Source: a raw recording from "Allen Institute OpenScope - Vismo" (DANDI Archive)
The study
Awake head-fixed mice, free to run on a wheel, view moving random dots while a multiplane two-photon microscope records V1 and higher visual areas together. It asks how cortical cell types and areas process visual motion and figure-ground interactions.

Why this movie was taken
It is one of many recordings, not chosen for what it shows, from a session varying dot speed (0.7, 3 or 6 stimulus units; coherence 100%). Pvalb-Cre;Ai162 mouse 731327; GCaMP6s in parvalbumin (PV) inhibitory interneurons brightens with calcium rises that follow firing. Left: V1, 251 µm deep. Right: rostrolateral area RL, 257 µm deep. Two of 8 planes shown, picked for visible cell bodies. Grey scale, fixed contrast set separately per panel, so brightness cannot be compared between panels. 0.936 µm per pixel, each panel about 375 µm wide. 158 frames over 0 to 49.68 s, about 0.32 s apart; each averages 3 raw frames, with 1 px smoothing, so fast changes are blurred. Planes were motion-corrected; bleaching was not corrected. No dots until 6.8 s, then 1 s of motion every 1.5 s: patch, background or both, in varied directions. The short gaps may let slow calcium signals overlap. Wheel speed is about 0 throughout, except a 1 cm/s mean at 27.5-30 s. No clock or stimulus marker is visible in the frames shown.

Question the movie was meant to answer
Does PV cell fluorescence in V1 and RL change with the moving dots, and if so in which cells and when?

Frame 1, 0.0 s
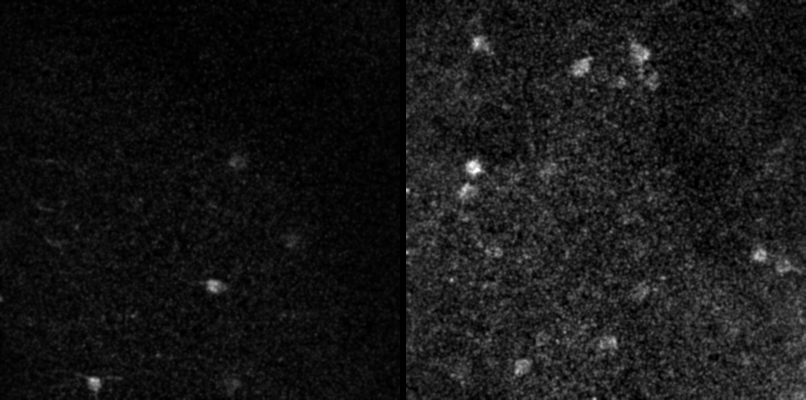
Parvalbumin interneurons, mostly fast-spiking basket cells, are the sparse inhibitory cells filmed here in V1 and RL, at a depth that is probably layer 2/3. In mouse cortex generally, they collect input from thalamus and from many nearby pyramidal cells, then inhibit those cells' somata and proximal dendrites within milliseconds, which sets gain and limits runaway excitation. V1 sends visual signals to RL, a higher area that also handles touch. Spikes open calcium channels, and GCaMP6s reports the calcium that enters, but slowly; because PV cells fire fast and buffer calcium strongly, the signal follows firing rate over about a second rather than single spikes.

The experiment asks whether moving dots shift this inhibition, and in which cells. At this moment no dots have appeared and the mouse is still, so the cells are at their spontaneous baseline. In V1 two somata stand out, one with thin processes extending sideways, and a few others are barely visible. RL shows about a dozen scattered somata, the brightest paired with a dimmer neighbour. The pyramidal cells between them are unlabelled, so the faint haze there is probably PV neurites plus noise. One frame cannot tell whether a bright cell is firing more or simply holds more indicator.

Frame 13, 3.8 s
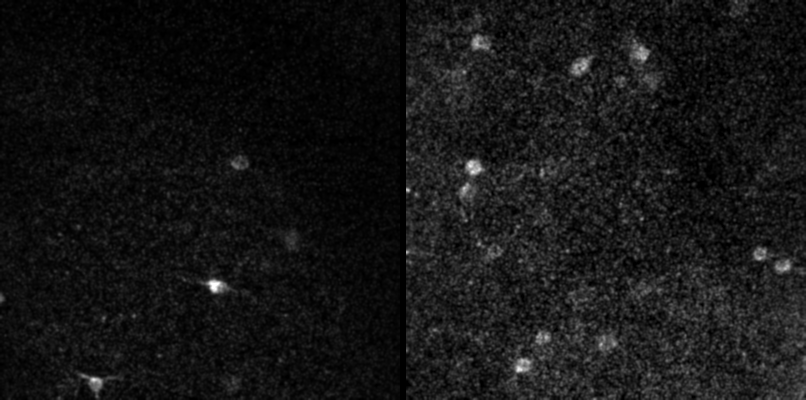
PV cells in both areas appear to be changing before any dots, so these changes cannot be visual motion responses. In V1 the central cell brightens gradually, most clearly by 3.8 s, and its dendrites come into view; the cell near the lower edge shows more of its processes from about 1.3 s. In RL, the dimmer member of the right-hand pair rises after about 2 s to match its partner, and a lower soma barely visible at first emerges by 1.3 s and stays. A nearby cell fades by 2.5 s, so the whole population is not rising together.

Spontaneous firing could do this: in awake cortex PV cells follow ongoing local network activity and arousal, even at rest. However, some somata now show sharper rings, as expected when the indicator is excluded from the nucleus, and new processes appear. A slight focal shift, which motion correction within the plane cannot remove, could explain much of the change. Later dot responses must exceed this unstable baseline.

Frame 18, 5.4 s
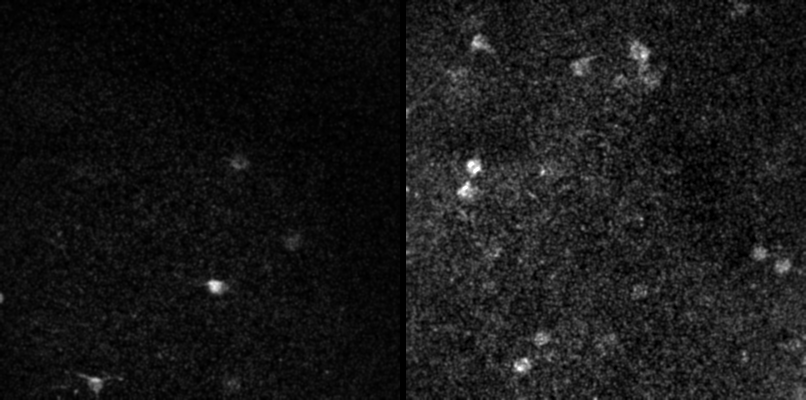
The PV cells are still without visual motion, and in RL they change in opposite directions. In the left-hand pair, the dimmer lower soma brightens gradually from about 4.4 s and nearly matches its steadily bright neighbour by 5.4 s. This slow climb suits calcium building up as firing increases, perhaps from local recurrent excitation, and would mean stronger inhibition of nearby pyramidal cells.

Other changes look more like tissue moving through the focal plane. An upper RL soma loses much of its round outline by 5.4 s while a process from it becomes clearer, the right-hand pair and a lower cell dim, and another faint soma emerges. In V1 the central cell's dendrites largely drop from view and the lower-edge soma dims slightly. Changes in both areas suggest a small axial brain movement, which strengthens the earlier doubt about the baseline. The rising RL soma may also have moved into focus, so its activity remains uncertain.

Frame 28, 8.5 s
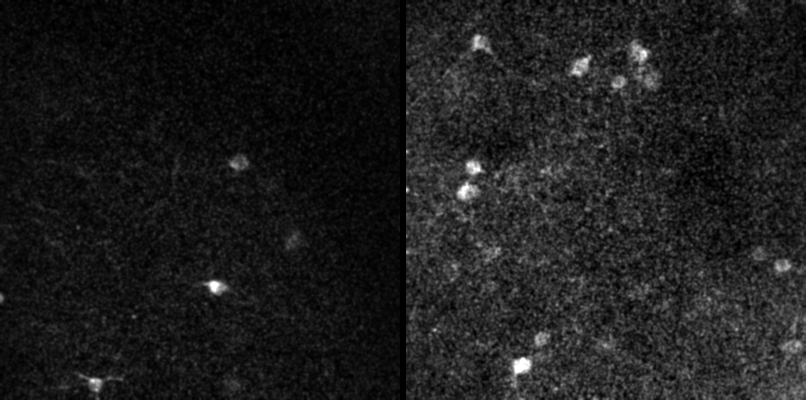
V1 PV neurites give the first sign of answering motion. The haze between V1 somata, pooled calcium in fine PV processes, barely lifts with the first patch of dots (6.8 s), then steps up by about a third at 8.5 s, just after the first whole background starts moving at 8.3 s. That exceeds anything before the dots. The patch may simply miss much of these cells' receptive fields, while a moving background reaches all of them through thalamus and local pyramidal cells. One step could still be spontaneous. The upper V1 soma also passes its earlier range from 7.9 s, roughly doubling by 8.5 s from its level near 6 s, so its climb starts before the background moves.

In RL, the lower bright soma is the most striking riser, but it had been climbing gradually since the start and jumps by 6.6 s, before any dots could drive slow GCaMP6s. It goes on rising to 8.5 s, so motion could add to the gain but did not start it. The lower left-pair soma and two upper somata were likewise strengthening by 6.3 s, with rounder outlines that suggest renewed focus. The right-hand pair dims by 7.6 s and only one member recovers by 8.5 s.

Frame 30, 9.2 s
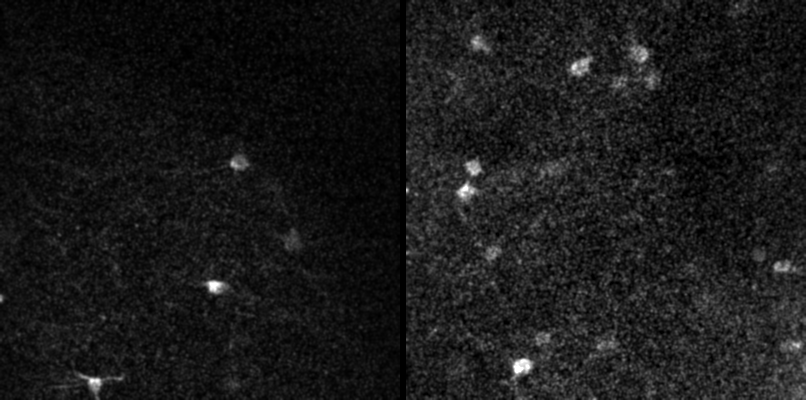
V1 PV cells gain signal together while the first moving background (8.3 to 9.3 s) is on. The neurite haze stays about 40% above its level at 8.2 s through 8.9-9.2 s, the lower-edge soma brightens by nearly half over the same second, and the upper and faint right-hand somata climb as well. Fine processes of these cells stand out with them. Thalamic and local pyramidal excitation of many PV cells at once would do this, spreading stronger inhibition through the local network. The central soma, already bright, does not join.

Some of the even haze could be stray screen light, and a small axial shift could sharpen processes. Neither readily explains somata rising above the tissue around them just as the background moves, but a single bout does not prove the link.

RL behaves differently. Its lower bright soma stays high with no clear further change, while the upper-left cell, the small upper cell and the haze between somata fade by 9.2 s, and a faint cell below the left-hand pair gains a clearer outline. These opposed changes give no sign that the same motion recruits RL inhibition as a group.

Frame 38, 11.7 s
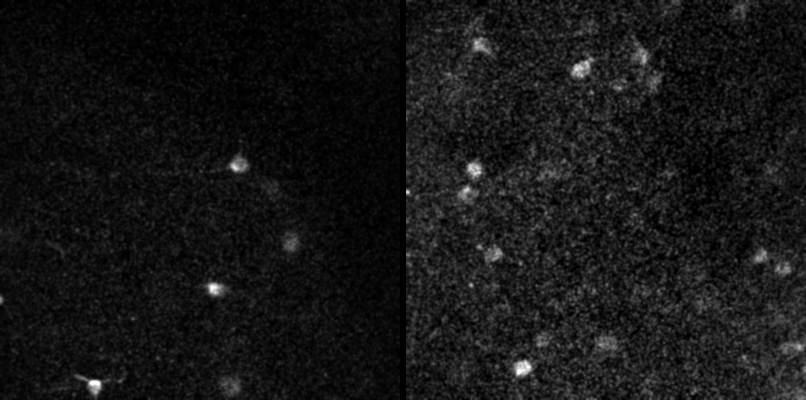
V1 PV cells rise together with the next background bout and ease once only a patch moves. From 9.5 s the upper and lower-edge somata, the faint right-hand cell and a bottom cell all strengthen, peaking near 10.8 s (the upper one by about half), as patch and background move together from 9.8 to 10.8 s. The upper soma becomes clear. By 11.7 s, after the patch alone starts at 11.3 s, the neurite haze has fallen back and the upper and lower-edge somata have dimmed. Widespread visual excitation that then stops fits this well, with GCaMP6s in somata clearing more slowly than the haze. The bottom cell keeps brightening, so it may be coming into focus; both areas also shift sideways together.

RL shows no such common rise. The lower member of the left-hand pair fades by 10.1-10.4 s while its upper neighbour stays bright, and the lower bright soma ends dimmer. The fainter right-hand cell strengthens from about 10.1 s to match its partner, but with tissue moving, its visual drive is not established. The dimming cells may be firing less, though that does not demonstrate inhibition.

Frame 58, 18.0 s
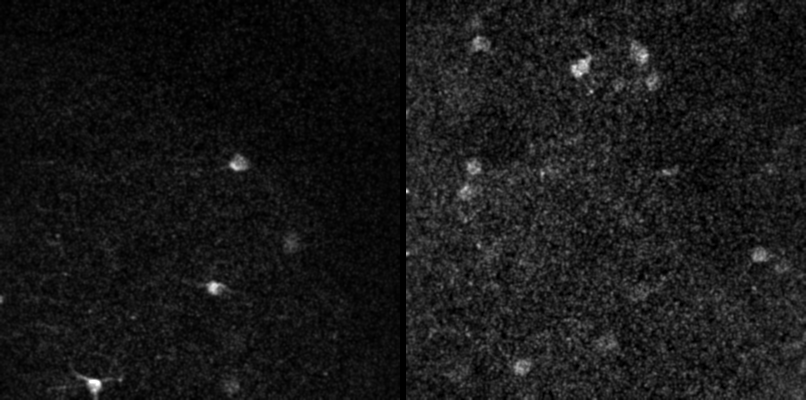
V1 PV cells now separate two kinds of motion. The neurite haze, upper soma and lower-edge soma fall through the patch-only bouts from 11.3 and 12.8 s, rise with patch plus background at 14.3 s, fall again with the patch alone at 15.8 s, and rise once more with patch plus background at 17.3 s. The upper soma runs from dim at 14.2 s to about half brighter at 15.2 s, dim at 16.5 s and brighter again at 18.0 s; the lower-edge cell keeps step, and the central one follows in part. Repetition makes background-driven excitation much likelier than chance drift. A patch may lie off these cells' receptive fields, or drive them too weakly to show.

RL PV cells mostly lose signal over the same seconds, with no shared rise at these bouts. The lower bright soma dims by 13.9 s and keeps edging down, the cell below the left-hand pair fades until nearly gone by 15.8 s, and the upper left-pair soma dims by 17-18 s. The fainter right-hand cell drops while its partner persists. Falling local drive or slow axial drift could do this. Bleaching alone fits poorly, because the brightest upper RL soma strengthens from 14-15 s.

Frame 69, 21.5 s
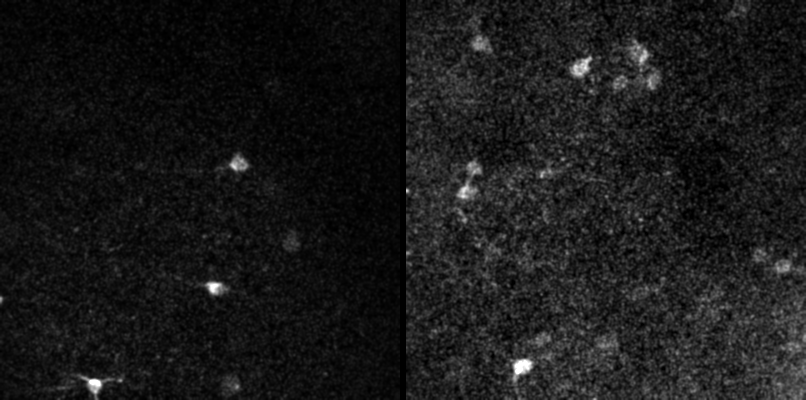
V1 PV cells again rise with two background bouts. The neurite haze climbs after motion starts at 18.8 s and again after 20.3 s, dropping back between. The upper soma roughly regains half its brightness by 19.9 s, slips by 20.6 s and recovers by 21.5 s, with the lower-edge cell in step, and the central soma strengthens by 21.5 s. This repeats the earlier bouts, so broad visual excitation of V1 PV cells is the best reading, and the inhibition they deliver probably rises with each background sweep.

In RL, one cell, the lower bright soma, has probably raised its firing. It brightens by 19.3 s, stays near that level, then jumps between 20.9 and 21.5 s, around the end of the second bout (20.3-21.3 s). Summed motion-driven calcium could do this, but the cell had dimmed through earlier bouts, so spontaneous drive remains possible, and a process appearing below it at 21.5 s could reflect focus.

The right-hand pair trades places as the brighter cell fades from 18.7 s, which adjacent somata at slightly different depths would do if tissue moved axially. The lower left-pair soma also brightens by 21.5 s.

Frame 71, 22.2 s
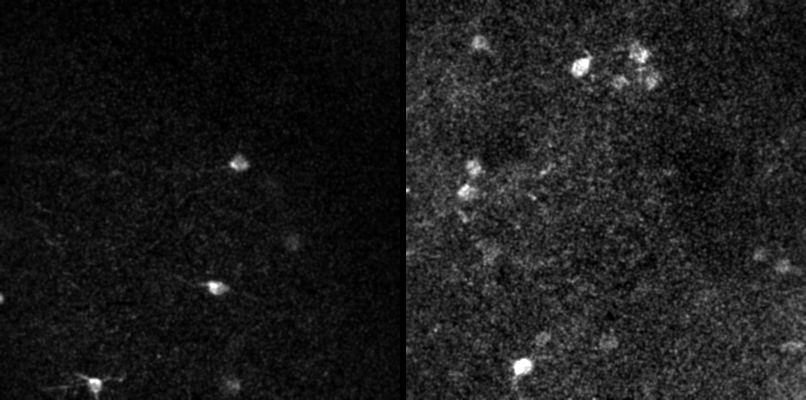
RL PV cells begin to gain signal together. The brightest upper soma is fuller at 21.8 s and brighter again at 22.2 s, while the other upper-right somata, both left-pair somata and the haze between cells also strengthen, and the lower bright soma holds its recent gain. A burst of local network activity that excites many PV cells at once would look like this. The patch bout starts only at 21.8 s and some of these cells were already rising, so calcium carried over from the background bout that ended at 21.3 s, or spontaneous activity, is as likely as a new response.

Focus may contribute. The brightest soma's outline becomes rounder, the process below the lower bright soma fades, and the link between the left-hand pair disappears as the upper cell rounds out. Haze and somata rising together is less easily explained by a shift that exchanges one cell for another, but does not exclude it.

V1 does not share the rise. With only the patch moving, its neurite haze shows no new step and the lower-edge soma dims slightly, in keeping with its preference for moving backgrounds so far.

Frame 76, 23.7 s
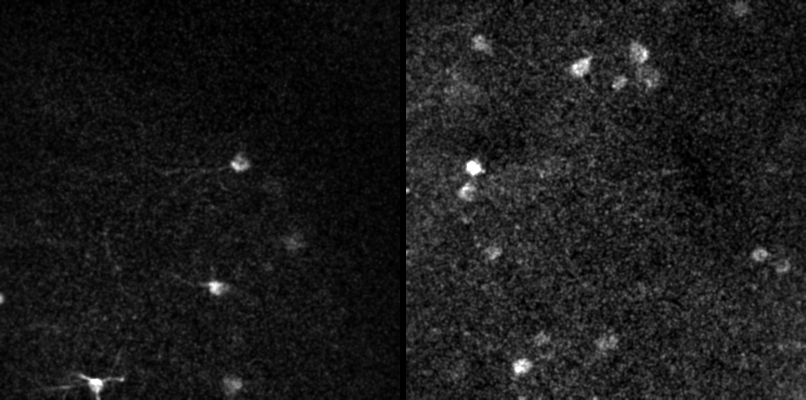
One RL PV cell, the upper member of the left-hand pair, probably raises its firing sharply at the crest of a wider RL gain. It begins to brighten by 22.5 s, jumps by 22.8 s and stays high through 23.7 s, at a level that saturates the display, so its true height is unknown. Its lower neighbour is slightly brighter until about 23.4 s and only then dims, and the upper-right somata and the cell below the left-hand pair also strengthen around 22.5-23.1 s. Shared excitation with an especially strong drive to one cell fits. The patch bout from 21.8 to 22.8 s could have helped, but the wider rise began by its start, so spontaneous activity remains possible.

The group gain is already passing. RL haze thins from its 22.2 s peak, the lower bright soma dims from about 23.1 s, and the brightest upper soma by 23.7 s. The right-hand pair trades places again, so axial movement may contribute.

V1 stays flat through the patch bout, then gains within half a second of patch plus background at 23.3 s: by 23.7 s its haze thickens, the lower-edge and bottom cells strengthen, and the upper cell's long process is clear. Background motion again recruits V1 PV cells.

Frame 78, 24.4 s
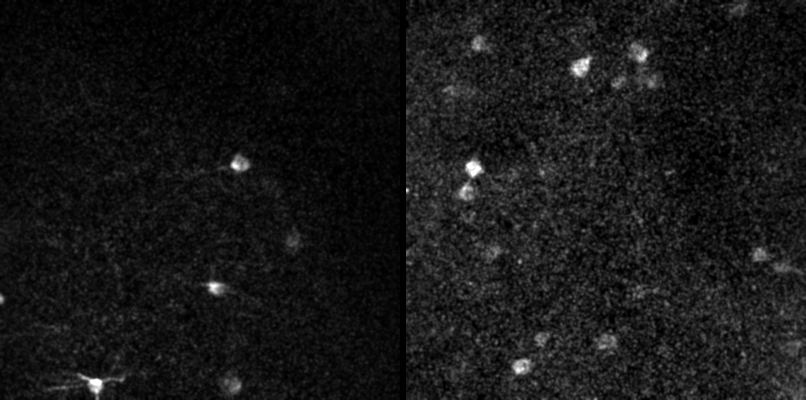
V1 PV cells reach a peak with the background bout that runs from 23.3 to 24.3 s and then start to ease. At 24.0 s the neurite haze, upper soma and lower-edge soma are strong, the lower-edge cell about half brighter than at 22.8 s. By 24.4 s the haze has dropped back while the two somata remain high. Pooled calcium in fine processes clearing before that in somata fits, since small processes have more surface for calcium extrusion, although any stray screen light would also leave the haze when the dots stop. The upper cell's ring fills in as its long process fades.

The upper left-pair RL cell holds nearly all of its recent gain at 24.0 and 24.4 s; its slight loss is within frame-to-frame variation. Slow GCaMP6s decay after a burst, or continued firing, could both hold it up. The same bout gives RL no shared rise: the lower bright soma keeps dimming, the small upper soma loses its round outline by 24.4 s, and the outer right-hand cell stays dim beside its partner. Thin processes between the left-pair somata change clarity, so some axial movement continues there.

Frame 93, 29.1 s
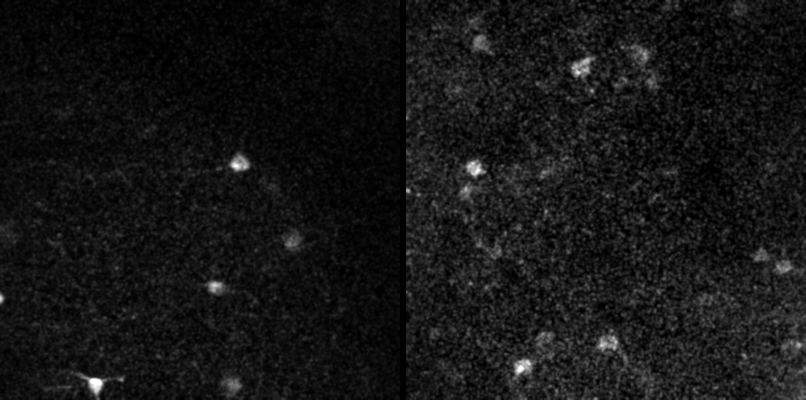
V1 PV cells stay strongly active as background bouts continue. The neurite haze rises with the bouts from 24.8 and 26.3 s and is high again at 28.2 s, and the upper and lower-edge somata climb in steps to new highs near 28.5-28.8 s, when the faint right-hand cell also strengthens. The mouse begins a slow walk (about 1 cm/s on average over 27.5-30 s) as the bout from 27.8 s plays. Walking raises PV activity during visual stimulation in mouse V1 (PMC5030095), so it may add to this late gain, but motion was already driving these cells and one walk cannot separate them. The central soma dims by 29.1 s.

RL cells keep their own course. The upper left-pair soma stays bright through 25.9 s, then falls from 26.6 s, before walking, as expected if firing eases and calcium clears. The lower bright soma instead nearly doubles between 26.9 and 27.5 s and then slowly eases, with the brightest upper soma rising at 27.5 s. This follows the end of the 26.3 s bout and precedes or just meets the walk, so the cause is open. The right-hand soma of the lower group strengthens by 28.5-29.1 s, but a process emerging below it suggests refocusing, and the upper-right somata fade.

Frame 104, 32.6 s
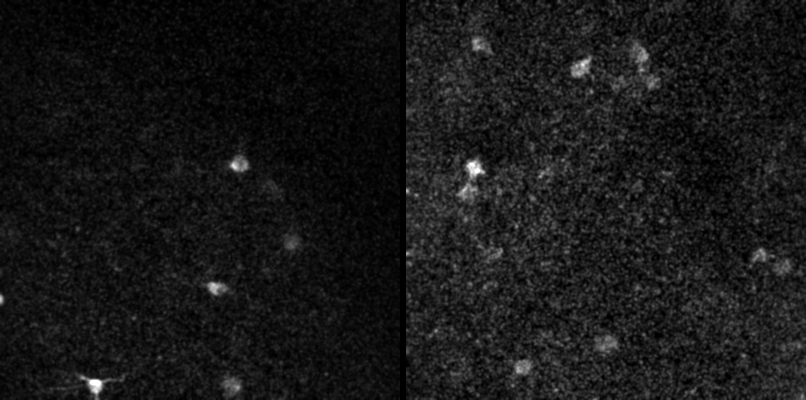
V1 PV cells show that their motion response is not automatic. The background bout from 29.3 s brings no rise: the neurite haze sinks to a low at 30.7 s and the upper and lower-edge somata dim as the walk ends near 30 s. The next, with patch and background from 30.8 s, lifts the haze by about 40% by 31.3 s and the upper soma by nearly half by 31.6 s, and the haze rises again by 32.6 s with the bout from 32.3 s. Loss of arousal drive after walking, or adaptation, could blunt the first response; its different direction and speed are other candidates.

RL cells diverge. The lower bright soma and its right-hand neighbour dim over about 3 s from 29.7 s, through these bouts. The upper left-pair soma stays bright and strengthens to 31.3 s, which argues against a common arousal effect in RL. Some of this is probably focus: the neighbour's process and the faint cell between the two lower somata fade early, the link joining the left-hand pair returns by 32.6 s, and the right-hand pair trades places again.

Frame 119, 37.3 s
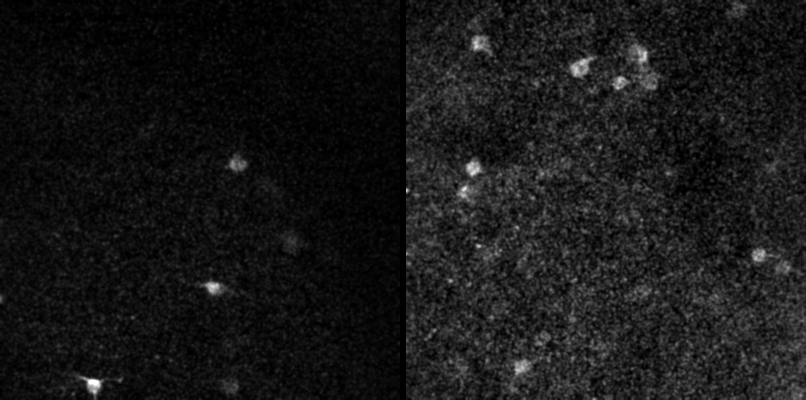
V1 PV cells fall quiet as background motion gives way to a patch. The neurite haze still rises with the patch-plus-background bout from 33.8 s, answers the background alone at 35.4 s only weakly, and then sits near its pre-dot level through the start of the patch bout at 36.9 s. The upper, faint right-hand and bottom cells fade over the same seconds, the upper one to about half its level at 34.8 s. Losing broad visual excitation would let slow somatic calcium clear in this way. The lower-edge cell falls less, and the central cell does the opposite, strengthening and showing more process by 37.3 s, so it is not driven like the others.

RL changes are mixed. The right-hand soma of the lower group fades and is essentially gone by 36.7-37.3 s; because resting GCaMP6s often leaves a quiet soma faintly visible, drift out of focus is likely there. The upper left-pair soma is bright until about 34.2 s, then dims with a darker centre. The small upper soma and the inner right-hand cell brighten by 37.3 s while the haze between RL somata slowly thickens, which may be a new rise in local activity or a different focal level.

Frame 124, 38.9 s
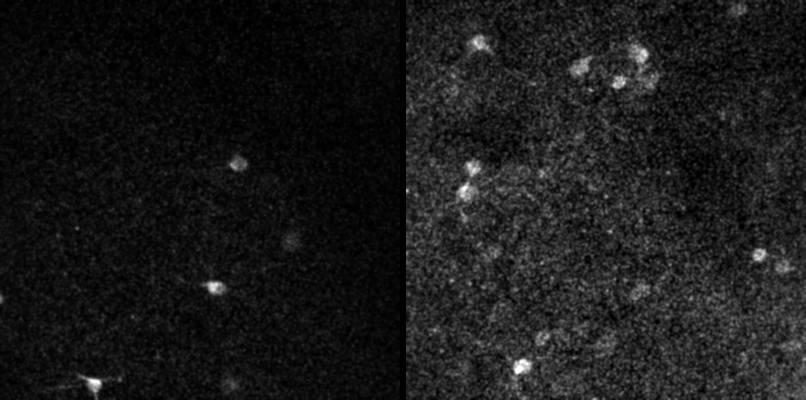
Several RL PV cells gain signal together while V1 stays quiet. The lower bright soma climbs from 38.0 s and is strong from 38.3 s, the lower left-pair soma nearly doubles by 38.9 s, the small upper and upper-right somata strengthen, and the haze between RL cells thickens steadily. Two patch-only bouts fall here, from 36.9 and 38.4 s. The haze was already rising before the first, and the lower bright soma's climb comes after it ended, so only slow summation of earlier excitation or spontaneous network activity could link them.

Refocusing remains a serious alternative. Both risers gain processes below them, faint outlines return across lower RL, and the brightest upper soma loses its compact body. Dim cells and neurites reappearing together is what tissue returning to one depth would give.

In V1 the neurite haze stays flat and low through both patch bouts, and the upper cell holds near its dimmest recent level. The lower-edge soma dims slightly as its lateral process extends, and only the central cell drifts up. V1 PV cells therefore give the patch little or no answer here, even at the fastest dot speed.

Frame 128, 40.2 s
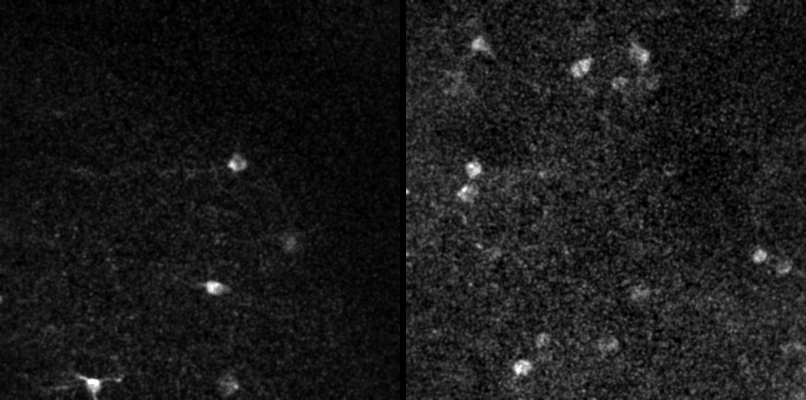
PV activity changes sides: RL loses its shared gain as V1 regains signal. In RL the lower bright soma and the haze between somata peak at 39.2 s, as the second fast patch bout ends, then fall to 40.2 s, the haze by about a quarter. Calcium clearing after a shared burst of firing fits, whether the patch or spontaneous activity caused it. Other RL cells do not all follow: the upper left-pair soma stays bright while its lower neighbour loses signal, and the small upper soma fades to about half.

In V1 the neurite haze starts up at 39.2-39.6 s, late in the patch bout, and is about 60% above its quiet level by 40.2 s, soon after the background begins at 39.9 s. The upper soma brightens with its long process visible and the lower-edge and bottom cells strengthen. The early start means the background did not trigger all of it; the fast patch may contribute, but the first fast patch brought no such rise. The clearest step belongs to the background, as in earlier bouts, although sharper processes also leave room for a focal shift.

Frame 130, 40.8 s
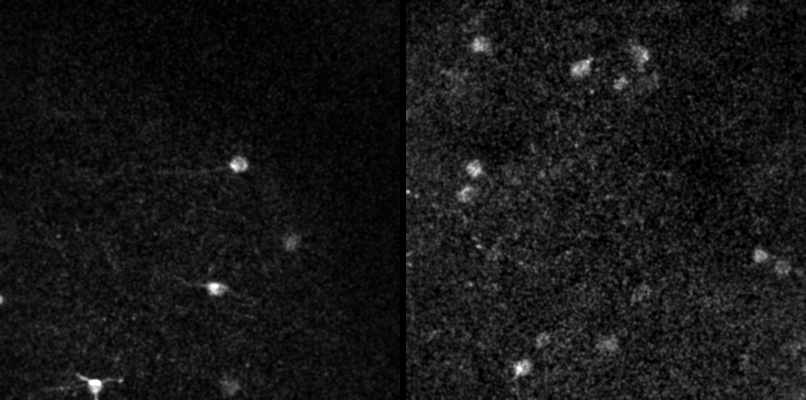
V1 PV cells respond strongly to the moving background (39.9-40.9 s) after a stretch with patches alone. The upper soma is nearly twice as bright by 40.8 s as at 39.9 s, the lower-edge cell gains about a third, and the faint right-hand cell strengthens with them, while the neurite haze is high at 40.5 s. Their processes show more continuously. Broad excitation reaching many PV cells, with somatic GCaMP6s lagging the neurites, explains this better than axial movement, because the same cells have risen together in earlier background bouts. The central soma, bright already, barely changes.

RL goes the other way, so this bout does not restore its recent gain. Both members of the left-hand pair dim by 40.8 s, the lower bright soma and inner right-hand cell weaken, and the haze between somata thins further. Easing local excitation with GCaMP6s still clearing calcium could produce this partly shared fall. Motion suppressing RL cells is possible, but one bout cannot show it. A process reappears below the lower bright soma as it dims and the upper-left cell changes shape, so focus again contributes, and the brightest upper soma changes little.

